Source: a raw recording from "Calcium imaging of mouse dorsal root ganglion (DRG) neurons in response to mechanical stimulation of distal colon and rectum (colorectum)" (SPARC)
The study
The authors image whole mouse dorsal root ganglia (DRGs) from T12 to S1, still connected to the colorectum ex vivo in warm Krebs solution, to characterise how colorectal sensory neurons respond to mechanical and chemical stimuli and where in the ganglia they lie.

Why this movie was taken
It is one of many recordings made across ganglia, animals and stimuli, not chosen for its content, and may be uneventful. It shows the L2 DRG of a female mouse (29.9 weeks, saline group). VGLUT2 sensory neurons express GCaMP6f (brighter when calcium rises); only a small share of them serve the colon. Judging from the file name, the stimulus is probably graded colorectal distension (15 to 60 mmHg); onset times are not recorded. Top: widefield fluorescence, reduced in size. Bottom: the same field, aligned, showing each spot's rise over baseline relative to its surroundings (black none, white 4%), lightly smoothed; it hides field-wide changes, and focus shifts, movement or debris can light it up. Rings or crescents there during shifts are probably dust on the optics. 175 frames, one in 12 of 2100, so brief events can be missed. No time stamps (complete recordings in this series last about 30 to 35 s); scale not recorded.

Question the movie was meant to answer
Do any neurons in this ganglion change their calcium signal during the recording, and if so which, where and when?

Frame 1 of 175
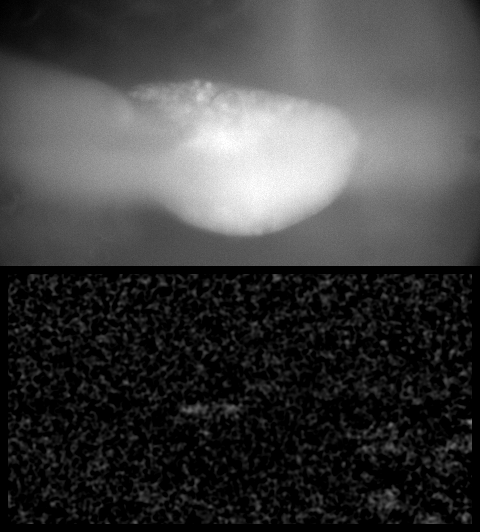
The L2 dorsal root ganglion bulges from its nerve trunk, with paler, out-of-focus tissue on either side that is probably root and spinal nerve. It houses the cell bodies of pseudounipolar sensory neurons, each with one axon branch to the periphery and one to the spinal cord. Stretching the colon wall opens mechanosensitive channels in afferent endings; if the endings fire, spikes travel past the ganglion and can invade the soma, where voltage-gated calcium channels admit calcium and GCaMP6f brightens. The probable distension therefore tests which somata receive colonic spikes. From other work, mouse colon afferents concentrate in thoracolumbar and lumbosacral ganglia, with L2 near the edge of the thoracolumbar supply, so few or no responders would be unsurprising.

At the start the neurons look quiet. Individual rounded somata can be resolved only along one upper margin, while the rest of the ganglion blurs into a glow from stacked, out-of-focus cells, so resting brightness says little about activity. The change map is mostly noise. A faint streak crosses the ganglion's brightest patch, but it is broader than a soma and more likely reflects slight movement; the weak patches beyond the ganglion, where no somata are resolved, are unlikely to be neuronal responses.

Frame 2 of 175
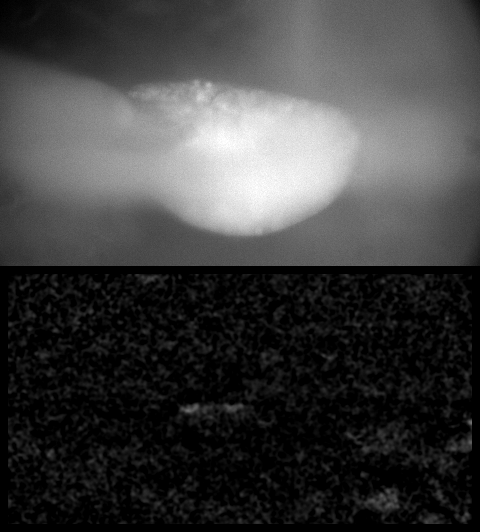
The sensory neurons still look quiet. No resolved soma along the ganglion's upper margin has brightened, and no compact, cell-sized spot has appeared in the change map. If this recording has the series' usual length, about 0.2 s has passed. That is long enough for GCaMP6f to begin reporting a spike burst, so there is no sign that a visible neuron started one here, though single spikes or deep cells could go undetected.

The streak across the brightest patch stays in place and is slightly clearer against weaker noise. Its straight edge and two brighter ends, spanning more than a soma, do not fit one neuron filling with calcium; a small displacement of bright tissue or a camera artifact is more likely. The weak patches outside the ganglion also persist without resolved cell bodies beneath them. Distension may not have begun, or its afferents may have their somata elsewhere; this interval cannot distinguish these possibilities.

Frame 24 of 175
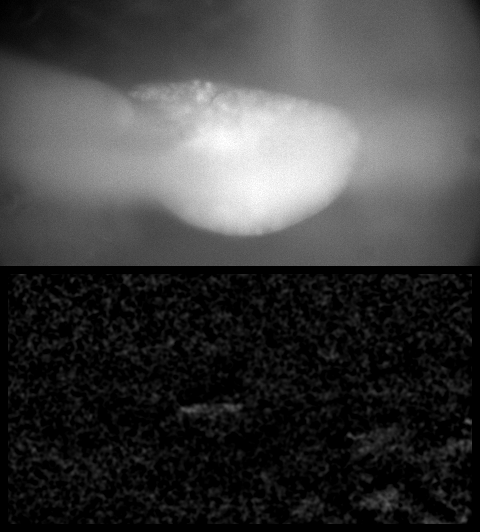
The L2 neurons remain quiet across this interval, about 4 s if the recording has the series' usual length. Somata along the upper margin keep their resting brightness, and no cell-sized spot rises and holds above the noise. Distension-evoked firing lasting a second or more should have built up calcium in a visible, well-focused soma, so either the stimulus has not begun or the resolvable neurons do not carry it. Deep cells remain untested, because their signal would be diluted by the surrounding glow.

The streak across the brightest patch flickers slightly but shows no clear onset or decay. Persistence alone could fit tonic firing, but a straight band wider than a soma does not; a fixed offset from slight displacement or the camera remains more likely. The patches outside the ganglion persist too, again without resolved somata beneath them.

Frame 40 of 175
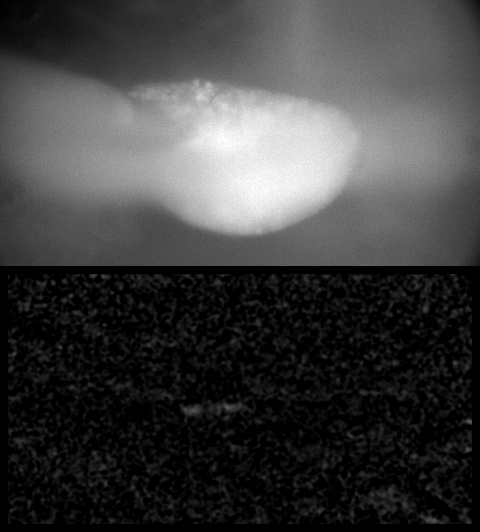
The L2 neurons show no calcium response over roughly another 3 s, assuming the usual recording length, but the ganglion makes its first small move. From about frame 26 it edges sideways across its nerve trunk, toward the margin with the resolved somata, by about a twentieth of a soma's width, and stays there. The patch beyond the distal bulge and the one below it fade as it does so. That decline could resemble calcium being cleared after activity, but the areas are diffuse and contain no visible cell bodies, so the shift explains it better.

A second recording of this ganglion makes the same small shift at the same point, and a third hints at it, which suggests a programmed event, possibly the first and gentlest pressure step, rather than random drift. If the colon is being stretched, the resolved somata along the upper margin are not carrying spike trains strong enough to load them with calcium: they hold their brightness relative to their surroundings, and no cell-sized spot rises and stays.

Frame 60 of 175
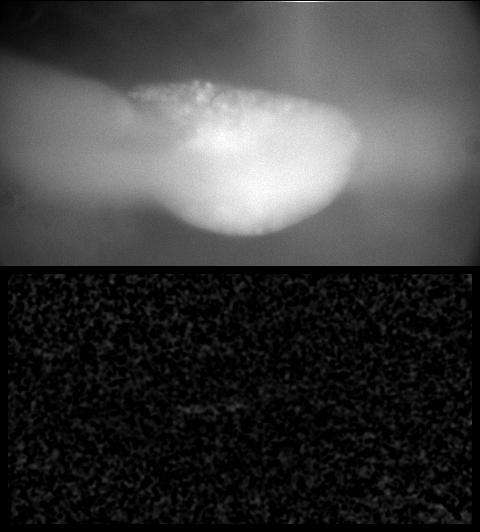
The L2 neurons still give no calcium response over this interval of roughly 3 to 4 s, assuming the usual recording length, while the preparation lets go of its first displacement and begins a larger one. At about frame 48 the ganglion returns to its starting position, and the streak over the brightest patch and the patches outside the ganglion strengthen together. At about frame 56 it starts to move sideways again, further than before, and the same signals sink nearly into the noise. Sites with and without cell bodies waxing and waning together fit movement, not firing.

The first displacement lasted about 4 s. In a comparable colorectum and ganglion preparation, pressure was stepped through 15, 30, 45 and 60 mmHg for 5 s each (PMC6513768), so a hold, a release and a larger move probably mark one pressure step ending and the next starting. The resolved somata along the upper margin keep their brightness throughout, and no cell-sized spot rises and decays as it would if stretch-evoked spikes had loaded a soma.

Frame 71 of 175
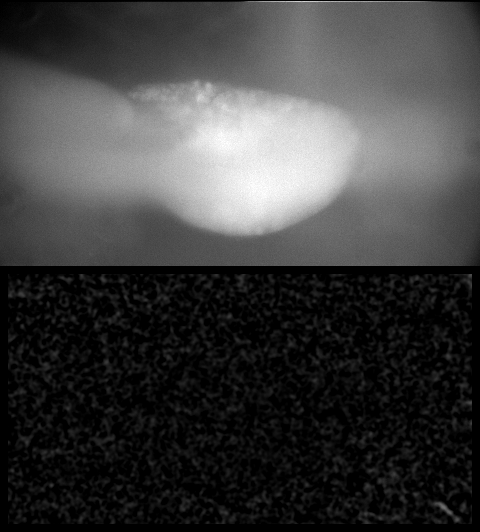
The L2 neurons stay quiet for roughly another 2 s, assuming the usual recording length, as the ganglion is held in its second displacement. It sits about a fifth of a soma's width from where it began and creeps only a little further, as soft tissue under steady load may do. Such a sustained hold fits a second pressure step better than free drift, although what links the colon to the movement is not visible.

The streak over the brightest patch fades gradually into the noise. Meanwhile a thin, slanted line sharpens far from the ganglion, beyond its distal end and off the nerve's path. Its steady strengthening could mimic a calcium rise, but it is narrow and has no soma or visible nerve beneath it, so an edge or dust mark offset by the creeping tissue is more likely. The resolved somata along the upper margin keep their brightness and no cell-sized spot rises inside the ganglion, so this probable step does not visibly recruit them.

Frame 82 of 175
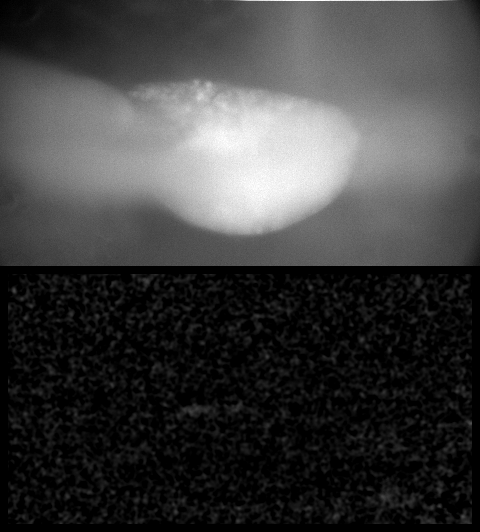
The L2 neurons remain without a calcium response for about another 2 s, assuming the usual recording length, while the preparation holds its second displacement and then releases it. The hold lasts some 25 sampled frames in all, between 4 and 5 s, and at frame 81 the ganglion springs more than half-way back toward its starting position in a single sampled step. That timing is close to the 5-s pressure steps used in a comparable preparation (PMC6513768), so the colon was probably deflated here.

The slanted line beyond the ganglion, present until just before, disappears at the release as the streak over the brightest patch returns. GCaMP6f in a soma usually takes several tenths of a second or longer to dim as calcium is cleared, so this near-simultaneous swap across distant sites fits recoil rather than one neuron recovering while another fires. The resolved somata along the upper margin hold their brightness through both the hold and the release, with no sign of firing at either.

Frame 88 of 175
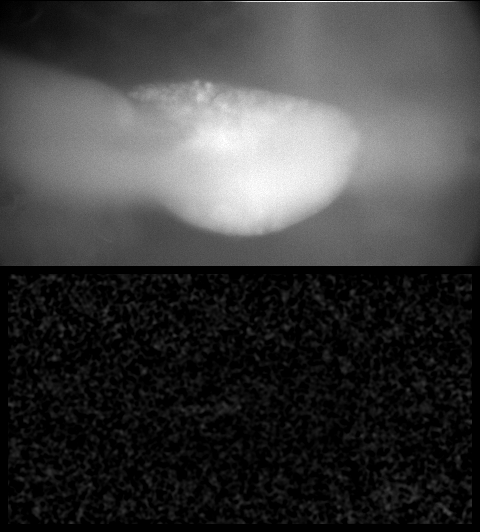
The L2 neurons stay quiet for about another second, assuming the usual recording length, as the ganglion settles back almost to its starting position and is then abruptly moved again. Over frames 82 to 87 the remaining displacement drains away, so the streak over the brightest patch and the patches beyond the ganglion strengthen together. In the last sampled step the ganglion jumps sideways, those signals drop, and the slanted line faintly reappears. Clearance usually dims GCaMP6f more gradually, so neurons recovering together cannot explain the drop.

The jump follows a rest of about seven sampled frames, little over a second and close to the rest before the second displacement. Regular rests between holds are what a programmed series of distensions would give, so this is probably the onset of a third step. Somata along the upper margin hold their brightness, and no cell-sized spot rises within the ganglion. Weak or deep responders remain possible.

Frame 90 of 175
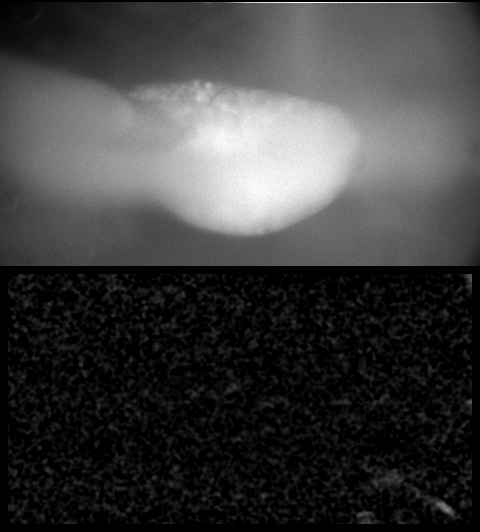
The L2 neurons show no convincing calcium response over this interval, about 0.4 s if the recording has the usual length, as the third displacement completes. Within two sampled steps the ganglion moves to about a third of a soma's width from its start, further than in either earlier displacement. Displacements that grow from one to the next are what graded distension would be expected to produce, so this strengthens the case that each marks a higher pressure.

The resolved somata along the upper margin keep their brightness. As the streak over the brightest patch fades, a faint smudge appears on that patch's side nearer those somata. A deep neuron recruited by the stretch could produce such a diffuse rise, but the smudge is barely above noise. Beyond the ganglion, the slanted line brightens sharply while a crescent and bright edges appear at the field's border. Dust and uneven illumination, fixed to the optics, are probably offset from the moving tissue there, and the smudge may have the same origin.

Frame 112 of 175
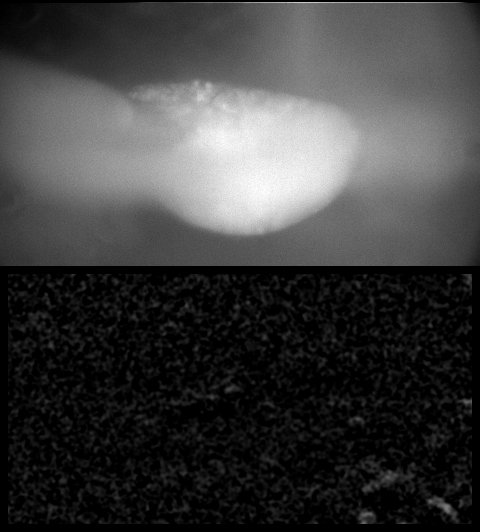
The L2 neurons still show no convincing calcium response over about 4 s, assuming the usual recording length, while the ganglion is held in its third displacement. It stays within a narrow range, a little over a third of a soma's width from its start, for the whole interval. A plateau this steady fits a sustained pressure step on the colon better than drift.

The smudge beside the brightest patch has become the best candidate: it persists, flickering, and is now a more compact spot with a faint line trailing toward the proximal side. A slowly adapting afferent firing through a sustained stretch could keep its soma loaded for this long. However, a darker band lies just beneath the spot and line, and a small curved signal appears at the ganglion's distal edge. Paired gain and loss, shared with a curve at the tissue edge and a ring-like mark outside the ganglion, fit dust and other fixed marks offset from the tissue better than firing. The resolved somata along the upper margin hold their brightness, so the probable step does not recruit them detectably.

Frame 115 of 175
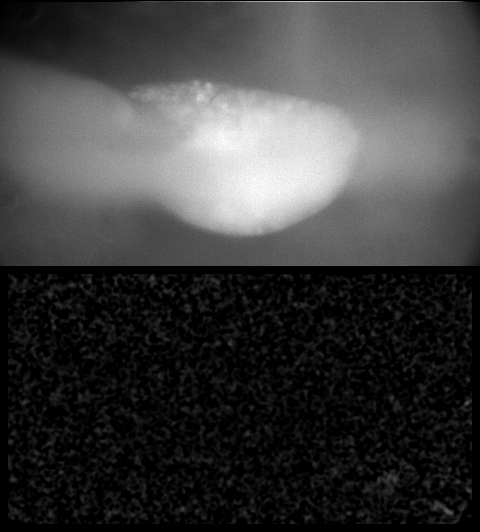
The L2 neurons still show no calcium response as the third displacement is released, and the best candidate goes in a way that argues against firing. Over about half a second, assuming the usual recording length, the spot and trailing line beside the brightest patch are almost lost by the first sampled step and gone by the next. A lightly loaded soma might clear its calcium almost that fast. However, the darker band beneath the spot fills in too, the signal at the ganglion's distal edge vanishes, and the ring and slanted line outside the ganglion fade over the same steps. One neuron recovering would not reverse all of these, whereas tissue recoiling would.

The ganglion travels only about half-way back to its starting position, so the pull has not fully relaxed or the tissue has crept under load. The hold lasted about 25 sampled frames, as the second did, which fits a timed pressure step ending here. Somata along the upper margin keep their brightness throughout the release.

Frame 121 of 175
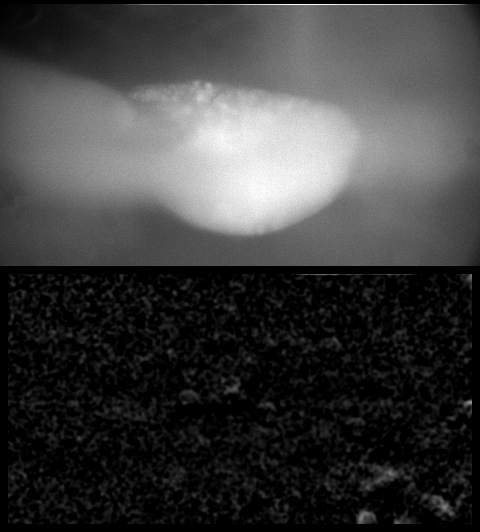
The L2 neurons show no convincing calcium response over about a second, assuming the usual recording length, but the preparation makes its largest and fastest move. After a rest of eight sampled frames, during which it recoils a little further, the ganglion jumps by about half a soma's width within one sampled step, well beyond its third displacement. A fourth and largest displacement after another regular rest is what a series of 15, 30, 45 and 60 mmHg steps, as used in a comparable preparation (PMC6513768), would predict. The colon has therefore probably just been stretched most strongly.

The ganglion stays at noise level until that last step, when two compact spots appear on the side of the brightest patch nearer the resolved somata. Two deep high-threshold neurons starting to fire could brighten this quickly. However, a flat, dark band opens just beneath them, and patches and arcs beyond the ganglion strengthen in the same step. Gain and loss appearing together favour displacement over firing. Somata along the upper margin keep their brightness, so nothing shows that stretch-evoked spikes reached them.

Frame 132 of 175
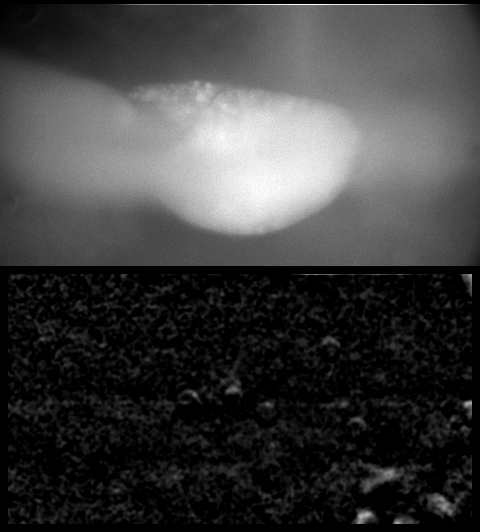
The L2 neurons still show no convincing calcium response over about 2 s, assuming the usual recording length, although the colon is probably held at its highest pressure. The ganglion stays at its largest displacement, about two-thirds of a soma's width from its start, creeping slightly further as loaded tissue may do. The two candidates beside the brightest patch persist but sharpen into thin arcs, whereas a soma filled with calcium should brighten as a disc, perhaps dimmer over its nucleus. Similar arcs, curving the same way, appear within the ganglion, near its distal edge and in tissue beyond it, and the distal-edge one briefly looks like a ring. Neurons firing together would not produce matching arcs where there are no cell bodies, but dust offset from the aligned tissue would.

These spots are therefore probably dust, and the flat band and earlier streak may be a fixed camera line, since a faint straight line now runs along the same level past the patch. Resolved somata along the upper margin keep their brightness, so they give no sign of sustained stretch-evoked firing even during this step.

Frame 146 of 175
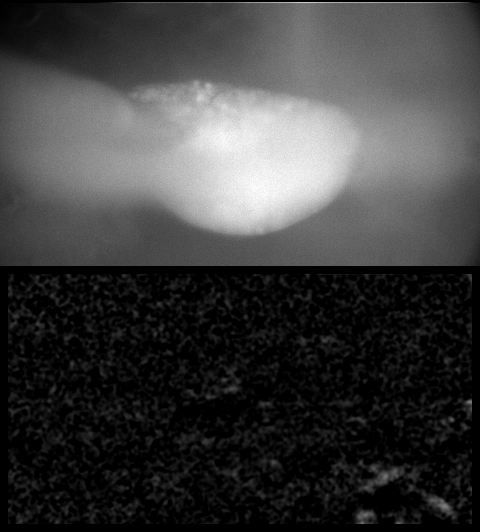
The L2 neurons still show no convincing calcium response over about 2.5 s, assuming the usual recording length, as the fourth displacement is held and then released. The arcs beside the brightest patch, near the distal edge and in tissue beyond the ganglion stay nearly steady, then all weaken together with the straight line in the last sampled step. Separate neurons clearing calcium would each dim at their own pace, and they could not take the line or the arcs outside the ganglion with them, so the candidates disappear as dust would.

The ganglion held its position for about 25 sampled frames, between 4 and 5 s and as long as the second and third holds, then sprang nearly half-way back in one step. That equal duration fits the end of the fourth and strongest pressure step. Somata along the upper margin keep their brightness during both the hold and the release, giving no sign that either evoked sustained firing in them.

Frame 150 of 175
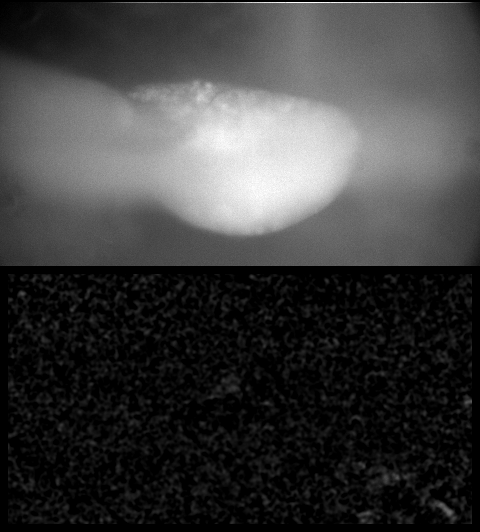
The L2 neurons stay quiet for roughly 0.7 s, assuming the usual recording length, while the preparation goes on recoiling after the probable end of the fourth pressure step. After the initial spring-back the ganglion moves more slowly toward its starting position, as stretched tissue or an emptying colon might. The broad patches beyond the ganglion weaken over successive sampled steps. So gradual a decline could resemble calcium clearance, but no cell bodies are visible there, and the slow recoil explains it better.

Within the ganglion, a faint smudge remains on the side of the brightest patch nearer the resolved somata, losing its linear edge without growing. A deep neuron still clearing calcium could look this diffuse, but the smudge lies where the displacement signals appeared and barely exceeds the noise. A small arc also persists at the distal edge; its thin curve still suits dust better than a filled soma. Somata along the upper margin hold their brightness, so neither a calcium tail nor an off-response to the release is visible in them.

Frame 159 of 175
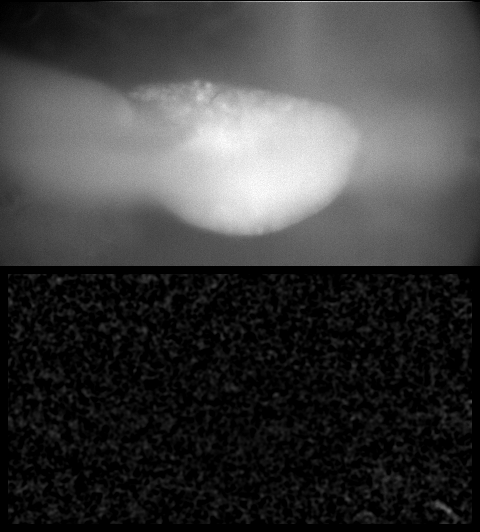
The L2 neurons remain without a calcium response for about another 1.5 s, assuming the usual recording length, and the last candidate inside the ganglion is lost. The smudge beside the brightest patch weakens at the first sampled step and is in the noise soon after. A lightly loaded deep neuron could clear calcium that fast. However, the small arc at the distal edge fades over the same steps, and the patches beyond the ganglion mostly follow, so continuing recoil explains the loss better.

That recoil is incomplete: the ganglion still lies about a fifth of a soma's width from where it began, and the slanted line beyond the distal end, which has no soma beneath it, outlasts everything else. Somata along the upper margin keep their brightness as the movement subsides. If the four displacements mark four distensions, as their timing suggests, these cells show neither sustained firing during the strongest one nor a calcium tail after it.

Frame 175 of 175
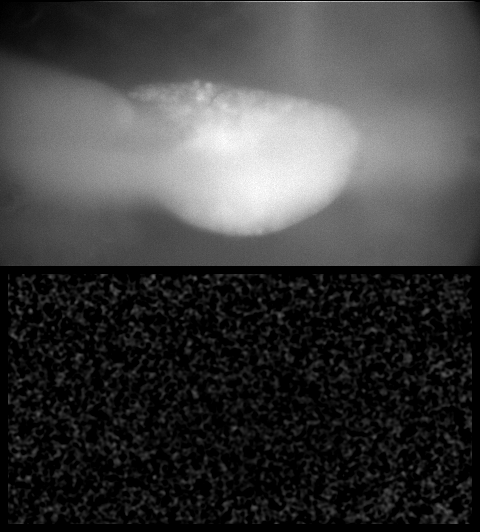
The L2 neurons end the recording as they began, with no convincing calcium response. Over this last stretch, about 3 s at the usual recording length, no cell-sized spot rises in the ganglion, and the resolved somata along the upper margin keep their brightness relative to their surroundings. The ganglion hardly moves: it stays about a fifth of a soma's width from where it began, so the preparation has not fully recovered from the probable distensions. The slanted line beyond the distal end holds, then fades into the noise over the last few sampled steps. The coarser speckle in the final frame covers tissue and background alike, which points to less noise averaging at the recording's end rather than neurons firing together.

Across the movie, every candidate came and went with displacement signals outside the ganglion, and the four growing displacements probably mark four pressure steps. The resolved neurons therefore probably do not serve the colon, or fired too little to load their somata detectably. Deep, weak or brief responders remain untested, so this ganglion cannot be called free of colonic neurons.

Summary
The L2 ganglion houses the cell bodies of sensory neurons that link peripheral tissue to the spinal cord. If colonic stretch makes afferent endings fire, spikes can invade the soma, where voltage-gated channels admit calcium and GCaMP6f brightens. No resolved soma did this. Apart from a slow dimming shared with the background, the neurons along the upper margin kept their brightness throughout, about 30 to 35 s at the usual recording length.

What changed was the preparation's position, in four growing, timed moves. The ganglion shifted sideways across its nerve trunk at about frames 26 to 47, 56 to 80, 88 to 112 and 121 to 145, holding for 4 to 5 s each time with rests of little over a second between. The holds reached about a twentieth, a fifth, a third to two-fifths and two-thirds of a soma's width from the start. It recovered almost fully after the first two, only partly after the last two, and ended about a fifth of a soma's width away. These are probably the four steps of graded distension.

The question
No convincing calcium response occurred in any neuron that could be assessed. Among 117 soma-like spots, none rose more than about 1.2% over its surroundings. A simulated 2% rise lasting about a second was always recovered in the upper-margin somata, and the same measure found rises of 11% and 28% in L6 ganglia of two other mice. The best candidates, beside the brightest patch and near the distal edge (frames 112 and 121 to 146), came and went with signals where there are no cell bodies, and frame 132 shows them as thin arcs, as expected of displaced dust.

The stimulus can probably be timed after all. Two other recordings of this ganglion move with the same time course (correlations of 0.99 and 0.96), and an L6 ganglion in another mouse switches position at about the same frames for the last three steps. Earlier work used 5-s steps of 15, 30, 45 and 60 mmHg (PMC6513768). The silence therefore probably spans all four pressures. Deep, weak or very brief responses remain untested.

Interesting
1. The ganglion's movement appears to report the stimulus. Confidence is high that it follows a programmed sequence and fairly high that this is the distension. The link is uncertain: the colon may pull through its nerves, its swelling may shift the bath, or the device may move the rig. Logging pressure, filming the colon, and repeating with the nerves cut or the colon mechanically isolated would separate these.

2. L2 may lie just outside the main colonic supply. Tracing places mouse distal colon afferents mostly in L6, with fewer at T13 to L1 (PMC11263295), so silence here fits the anatomy, but one ganglion cannot establish it. Colonic retrograde tracing in the same ganglion, and potassium depolarisation at the end of the recording, would separate cells that do not serve the colon from cells that cannot respond.

3. Neighbouring somata along the upper margin differ in resting brightness, and the differences persist. Reporter expression, resting calcium, cell size or depth could explain them; the difference is clear, the cause is not. Volumetric imaging with a calcium-independent reference, followed by subtype staining, would help.

